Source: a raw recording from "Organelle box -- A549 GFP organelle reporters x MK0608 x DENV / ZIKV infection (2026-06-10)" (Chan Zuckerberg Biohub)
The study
Live A549 human lung adenocarcinoma cells, each well with one GFP organelle marker and one mCherry virus reporter, are filmed uninfected or infected, with MK-0608 (an inhibitor of viral genome replication) or DMSO vehicle.

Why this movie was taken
It is one of 16 fields of the Zika virus plus 30 uM MK-0608 condition; the same marker was filmed in Zika plus DMSO and in uninfected cells with either treatment. Top left: GFP-TOMM20 (mitochondrial outer membrane), a maximum projection that may not span the cells' whole depth. Top right: label-free phase, one plane. Bottom left: mCherry pAL17, a ZIKV translocation sensor; from general knowledge, such sensors are anchored in the endoplasmic reticulum and move into the nucleus when cut by viral protease. Bottom right: merge, GFP green, mCherry magenta. Spinning-disk confocal, 0.352 µm per pixel. Only 4 frames, at 0, 6, 12 and 18 h; filming began a few hours after virus addition, dose not given. Fluorescence is shown at gamma 0.7 and the brightest parts can saturate; bleaching, drift and focus are uncorrected. Cells can move, divide or detach unseen between frames.

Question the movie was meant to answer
What happens, if anything, to the mitochondria, the sensor signal and the cells over 18 h in this condition?

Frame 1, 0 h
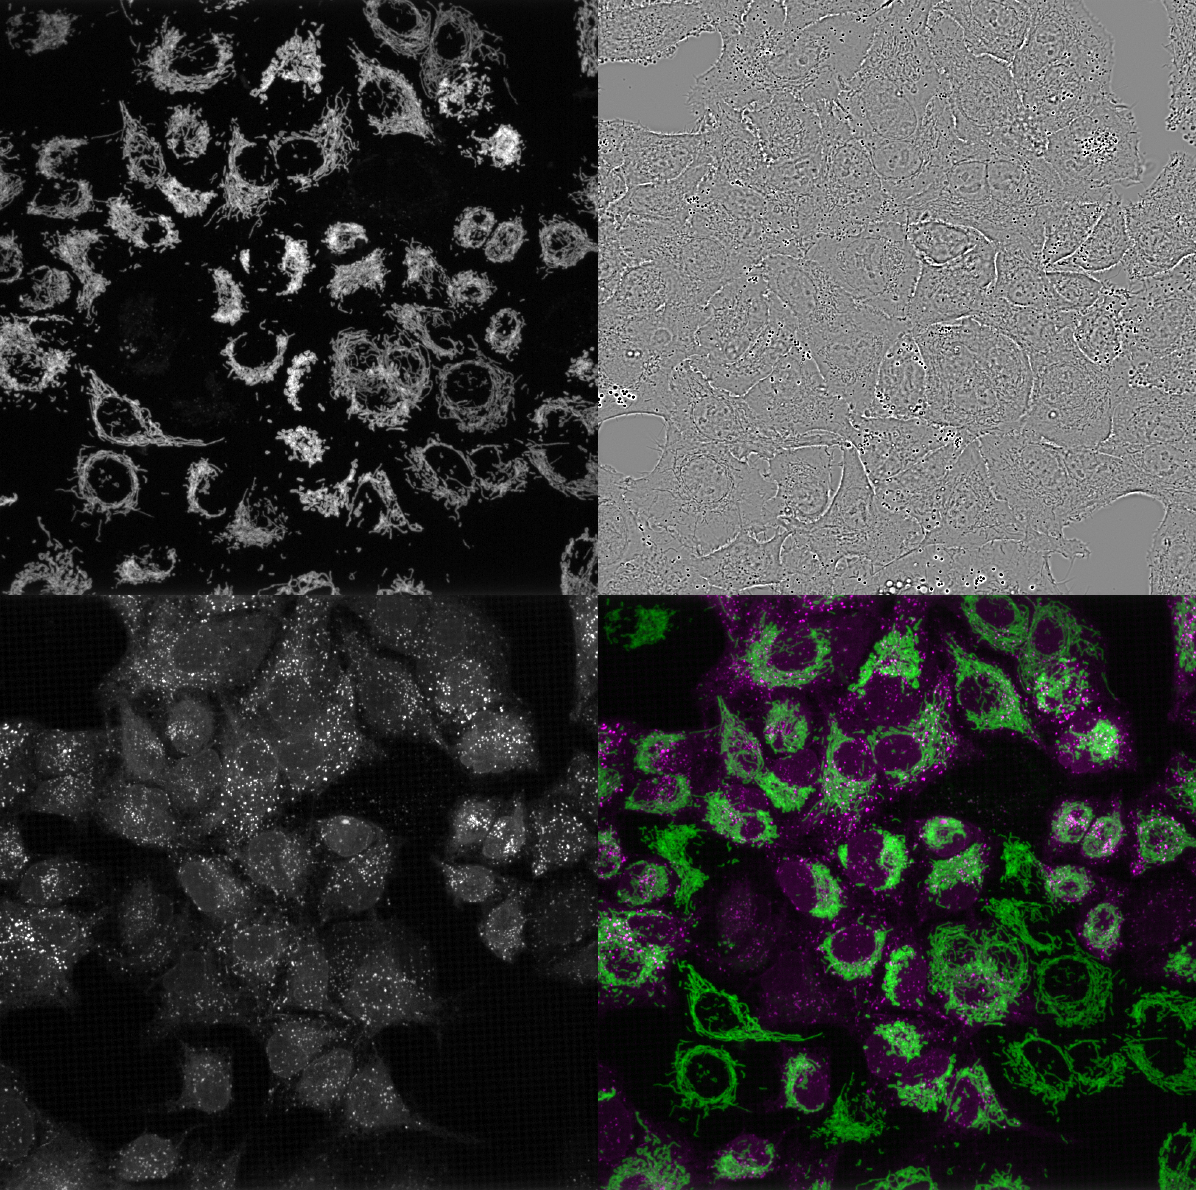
These A549 lung epithelial cells carry two reporters. TOMM20, a receptor of the mitochondrial import machinery, outlines organelles that continually fuse, divide and travel along microtubules. The pAL17 sensor should stay tethered to the ER until Zika's NS2B-NS3 protease cuts it and frees mCherry to enter the nucleus. That protease is made by translating viral RNA, so incoming genomes can yield a little, but large amounts normally need replication. MK-0608, a nucleoside analogue, blocks the viral polymerase, so the experiment asks whether cells exposed to virus keep their mitochondria and an uncut sensor.

The cells now form a spread, nearly confluent sheet with a few open gaps and no obvious wave of rounding or death. Mitochondria already vary: many cells hold long filaments ringing the nucleus, while others pack short, dense ones into a crescent on one side. This early, the variety probably reflects ordinary differences between cells rather than infection. Expression is mosaic, with some cells nearly lacking one reporter.

The sensor is diffuse with many bright puncta, perhaps mCherry accumulating in lysosomes. Some nuclei, including ones beside mitochondrial crescents, already contain diffuse signal, so nuclear mCherry alone cannot identify infection; a rise over time would be more telling.

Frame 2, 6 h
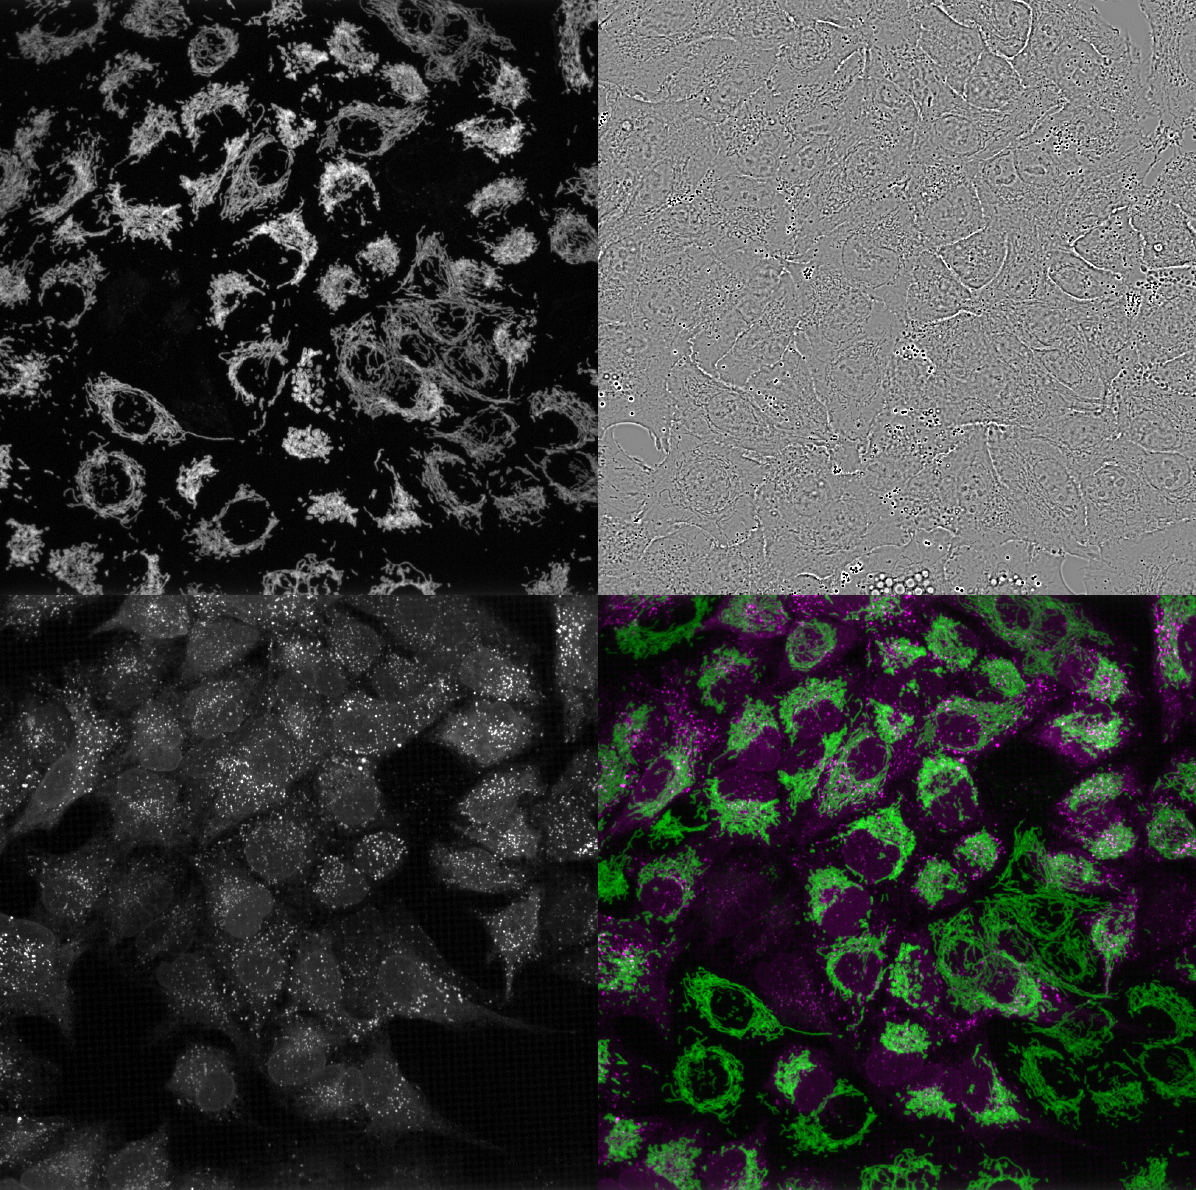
The sheet is healing its gaps: the cells have spread and crept into the open spaces, so in phase the large upper gap is closed and others have shrunk. A549 cells do this readily, and it takes working actin and adhesion, so any virus or drug effect has not visibly stopped it.

Mitochondria diverge from cell to cell. The neighbours near the lower left keep filaments encircling their nuclei, while a cell near the centre, whose crescent was already knobbly, now holds separate, swollen-looking globules. Fission combined with swelling would produce this, probably from stress in that cell. Several other cells hold short, compact mitochondria, but many did at the start. Similar beaded clusters occur in uninfected, vehicle-treated cells filmed alongside, so neither Zika nor MK-0608 is needed to make them. Either could still add to them: 2'-C-methyl ribonucleosides like this drug can inhibit mitochondrial RNA polymerase (PMC3499576).

The sensor shows no field-wide nuclear surge. Some nuclei stand out softly, as before, and puncta persist, which fits little protease activity but cannot prove that replication is blocked. At this time a field of Zika-infected cells without the drug shows no surge either, so it is too early for the sensor to tell the two apart.

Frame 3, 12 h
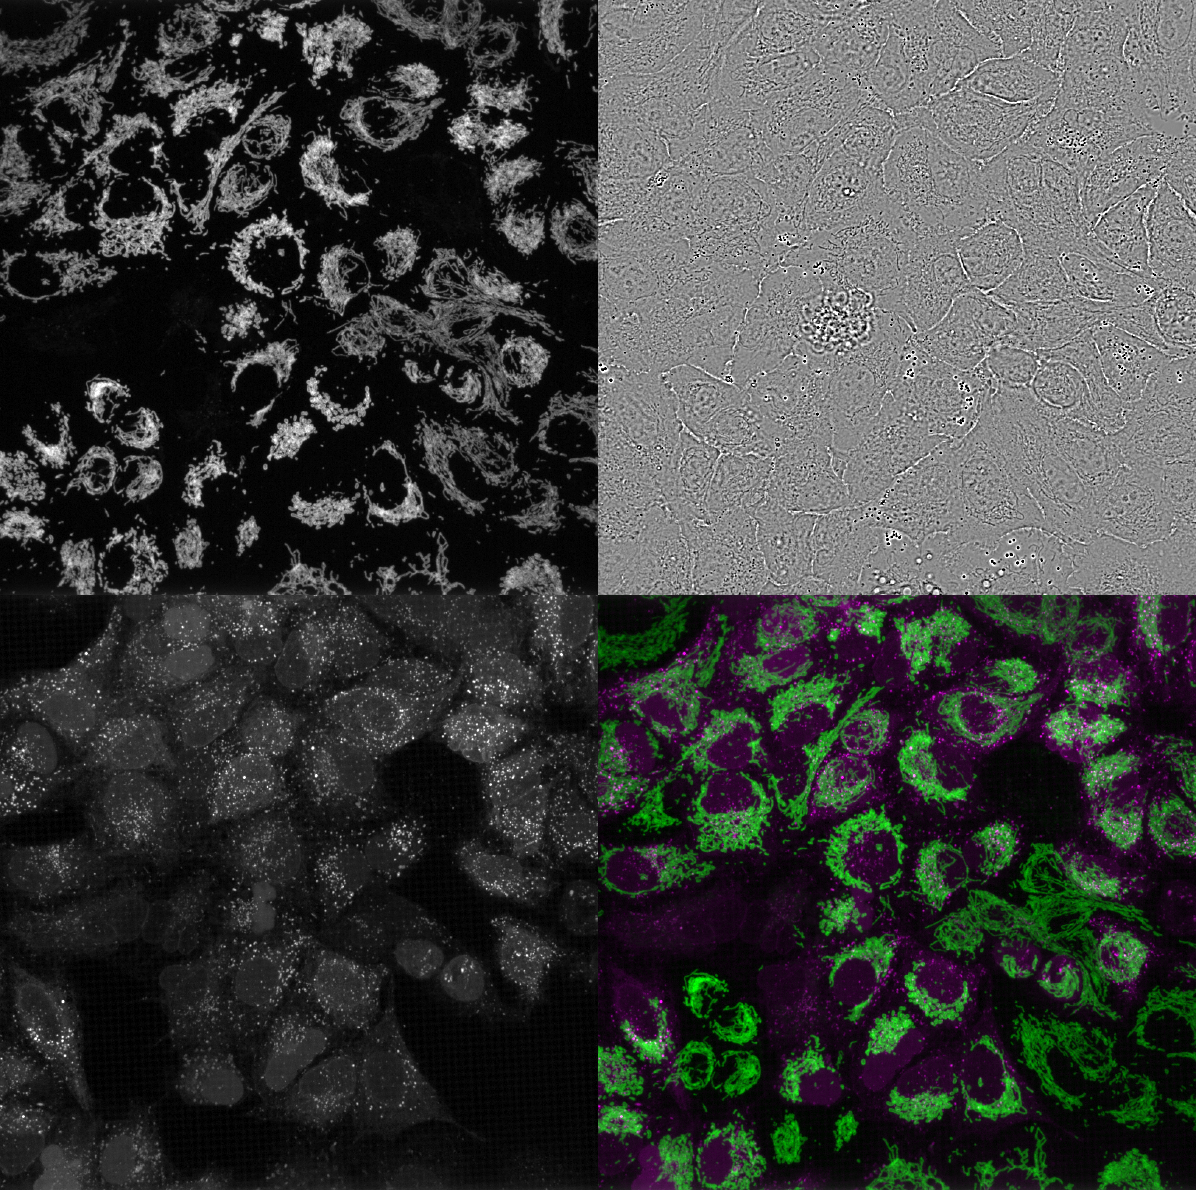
A few cells now begin to move sensor into their nuclei, while the sheet goes on proliferating. The clearest are two neighbouring nuclei in the upper left, roughly 1.5 times as bright as most nuclei here, with several fainter ones along the lower left. They are evenly filled while puncta and some diffuse sensor remain in the cytoplasm, so any release is partial. Limited cleavage by Zika protease would explain this; bleaching cannot brighten a nucleus. In Zika-infected cells without MK-0608 filmed alongside, many nuclei are already strongly filled by now, whereas uninfected fields stay almost unchanged. The drug is therefore probably holding most of these cells back.

Where two neighbours near the lower left had mitochondria ringing their nuclei, four small compact cells now lie in two pairs, most simply because both divided between frames and shared out their mitochondria. Another close pair of small, rounded cells, right of centre, also looks like recent daughters.

Just left of centre, one cell has contracted into a mass of blebs over clumped, beaded mitochondria. Its nucleus is probably the smooth, two-lobed sensor body beside them, about 18 by 9 µm, where a larger kidney-shaped nucleus lay at 6 h. Apoptosis would produce this, but cells can also bleb reversibly, and this one frame cannot tell which.

The globular mitochondria persist in what is probably the same central cell, now as an arc of beads around its nucleus, and more neighbours, mostly toward the lower edge, carry short, swollen ones. Filaments survive right of centre, so the stress remains patchy.

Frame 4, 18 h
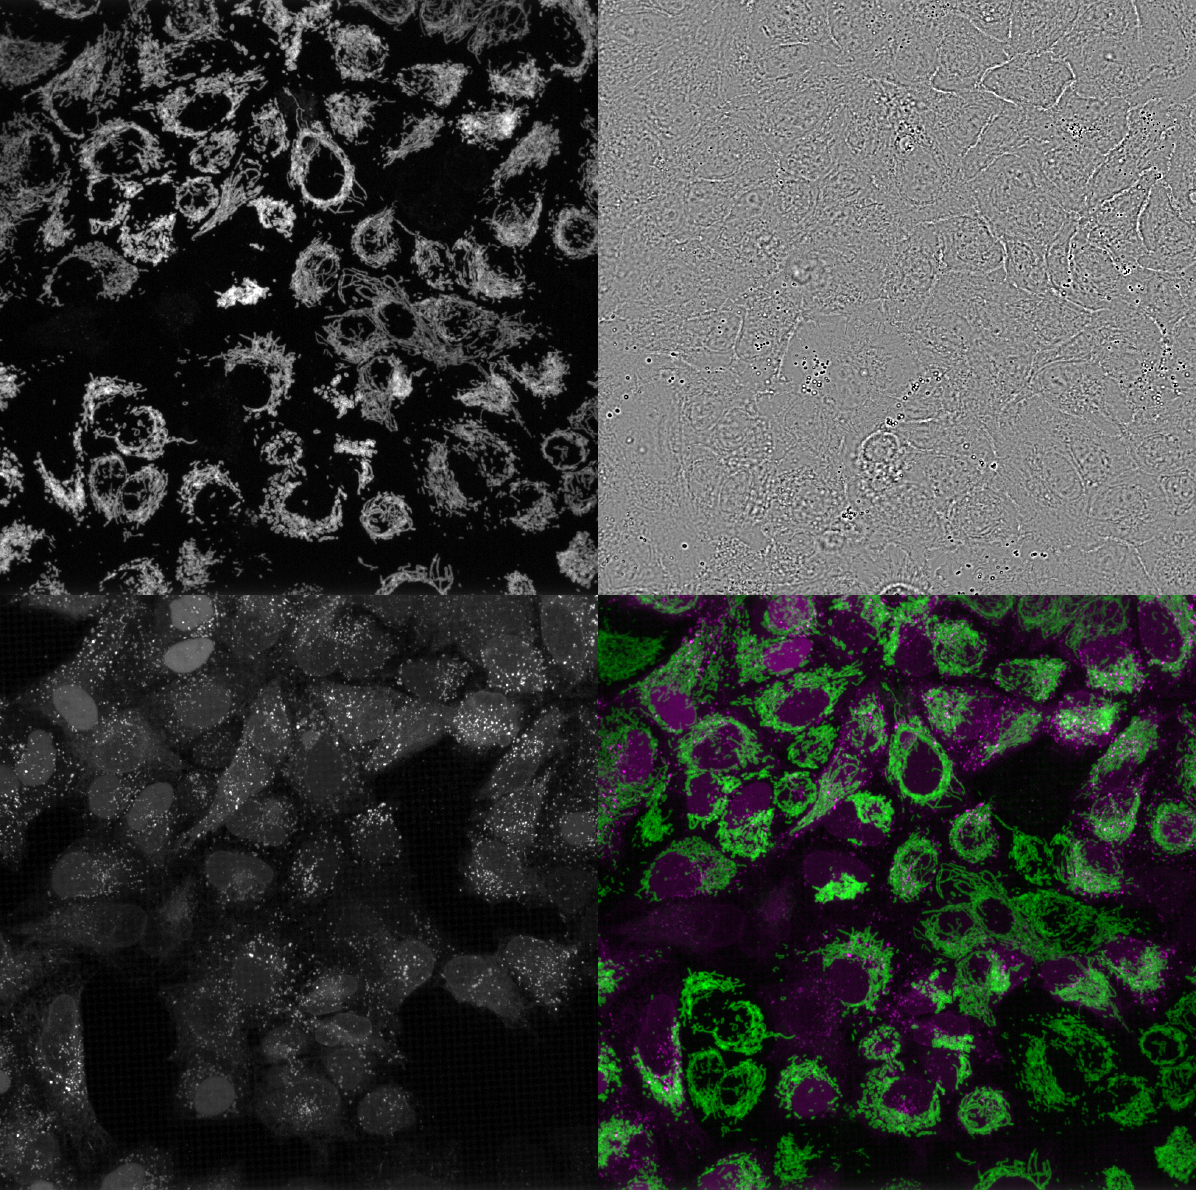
A minority of cells have now clearly moved sensor into their nuclei, while the sheet stays largely intact. About eight nuclei, five of them in the upper left and the others near the lower and right edges, are smooth, sharply bounded and at least 2.5 times brighter than their surroundings. The upper-left pair that stood out at 12 h, if these are the same nuclei, has brightened about 1.6-fold, and cytoplasmic puncta remain.

Zika protease cutting the sensor is the likeliest cause. Nuclei filled like this are nearly absent from three uninfected fields at this time, two of them with the drug, while a Zika field without it has about 36. In a related dengue sensor, nuclear signal begins about 8 h after infection and then climbs (PMC9640912), which fits the late rise here. Replication therefore probably escaped MK-0608 in a few cells, or began before the drug acted, while the drug held it back in most. Sensor-poor cells cannot report, so infection may be wider than it looks.

Nuclear signal does not track mitochondrial damage: some bright nuclei lie among filaments, others among short rods, whereas a rounded, bubbly cell near the lower edge has fragmented mitochondria and a dim sensor. Its neighbours look vesicular in phase, suggesting patchy stress, though the phase plane is softer here. Elsewhere networks remain filamentous, and the small lower-left cells, probably daughters, have partly re-spread. Swollen, beaded mitochondria also appear in uninfected, vehicle-treated cells, so they are not a sign of virus.

The blebbed mass has gone. A cell with a compact mitochondrial clump and a full-sized nucleus lies nearby, so the blebbing cell may have recovered, or died and detached unseen.

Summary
TOMM20 marks mitochondria whose shape reflects the balance of fusion, fission and swelling. The pAL17 sensor should release nuclear mCherry when Zika protease cuts it. MK-0608 should limit that protease by blocking genome replication, as it does for Zika in other cells (PMC4862633).

At 0 h the A549 cells formed a gapped sheet with mixed mitochondrial shapes, punctate sensor and some nuclei already faintly filled, as in uninfected cells. By 6 h they had spread over most of the open space, and one central cell held globular mitochondria. By 12 h two pairs of small cells, probably daughters, had replaced two neighbours at the lower left, and beaded mitochondria lay near the earlier globular cell, although six-hour gaps make its identity uncertain. A few nuclei had begun to fill with sensor, and one cell was blebbing heavily; its fate is unresolved.

By 18 h about eight nuclei, five of them in the upper left, stood at least 2.5 times brighter than their surroundings. Cells near the lower edge looked vesicular, one of them rounded with fragmented mitochondria. Most cells stayed spread, and many kept filaments.

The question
This movie, read beside a few control fields, answers in part. Most mitochondrial networks persisted, with patchy fragmentation and swelling (6, 12 and 18 h). Nuclear sensor rose in a minority of cells, first at 12 h and clearly at 18 h. The sheet kept spreading and probably dividing (6 and 12 h), with local blebbing or rounding (12 and 18 h).

At 18 h, strongly filled nuclei numbered about eight here, about 11 in another field of this well, about 36 in a Zika plus DMSO field, and none or one in each of three uninfected fields (two with drug, one with vehicle). So the nuclear signal probably reports Zika protease, and MK-0608 probably delays or limits it without abolishing it. The counts are automatic and come from few fields, with a single Zika plus DMSO field, and the sensor is not a direct measure of viral RNA. Mitochondrial beading cannot be credited to virus or drug, because uninfected vehicle cells show it too.

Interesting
1. Filled nuclei gather among upper-left neighbours. This could mean local spread of infection, daughters of one infected cell, or a patch of cells expressing more sensor. The brightening is clear and its link to infection likely; the reason for the cluster is a guess. Tracking lineages at short intervals, staining viral NS3 and filming a cleavage-resistant sensor would separate these.

2. Sensor-poor cells, especially at the lower left and lower right, tend to keep longer mitochondrial filaments than sensor-rich ones. Connected mitochondrial length was about twofold greater in sensor-poor areas at 0 h, and the difference had almost gone by 18 h. Uninfected fields show a similar bias, so infection does not explain it; the sensor could burden the ER, or clones could simply differ. The correlation is weak, so I hold it loosely. Measuring both per cell, and comparing cells without the sensor, would test it.

3. Vesicular cells cluster near the lower edge at 18 h. Zika induces vacuoles in neural progenitors (PMC9555206), but an uninfected vehicle field also contains a few bubbly cells, so drug-free, virus-free stress can look similar. The texture is visible, though phase focus is softer at 18 h; its identity is a guess. ER and lysosome markers plus viral RNA staining in all four conditions would help.

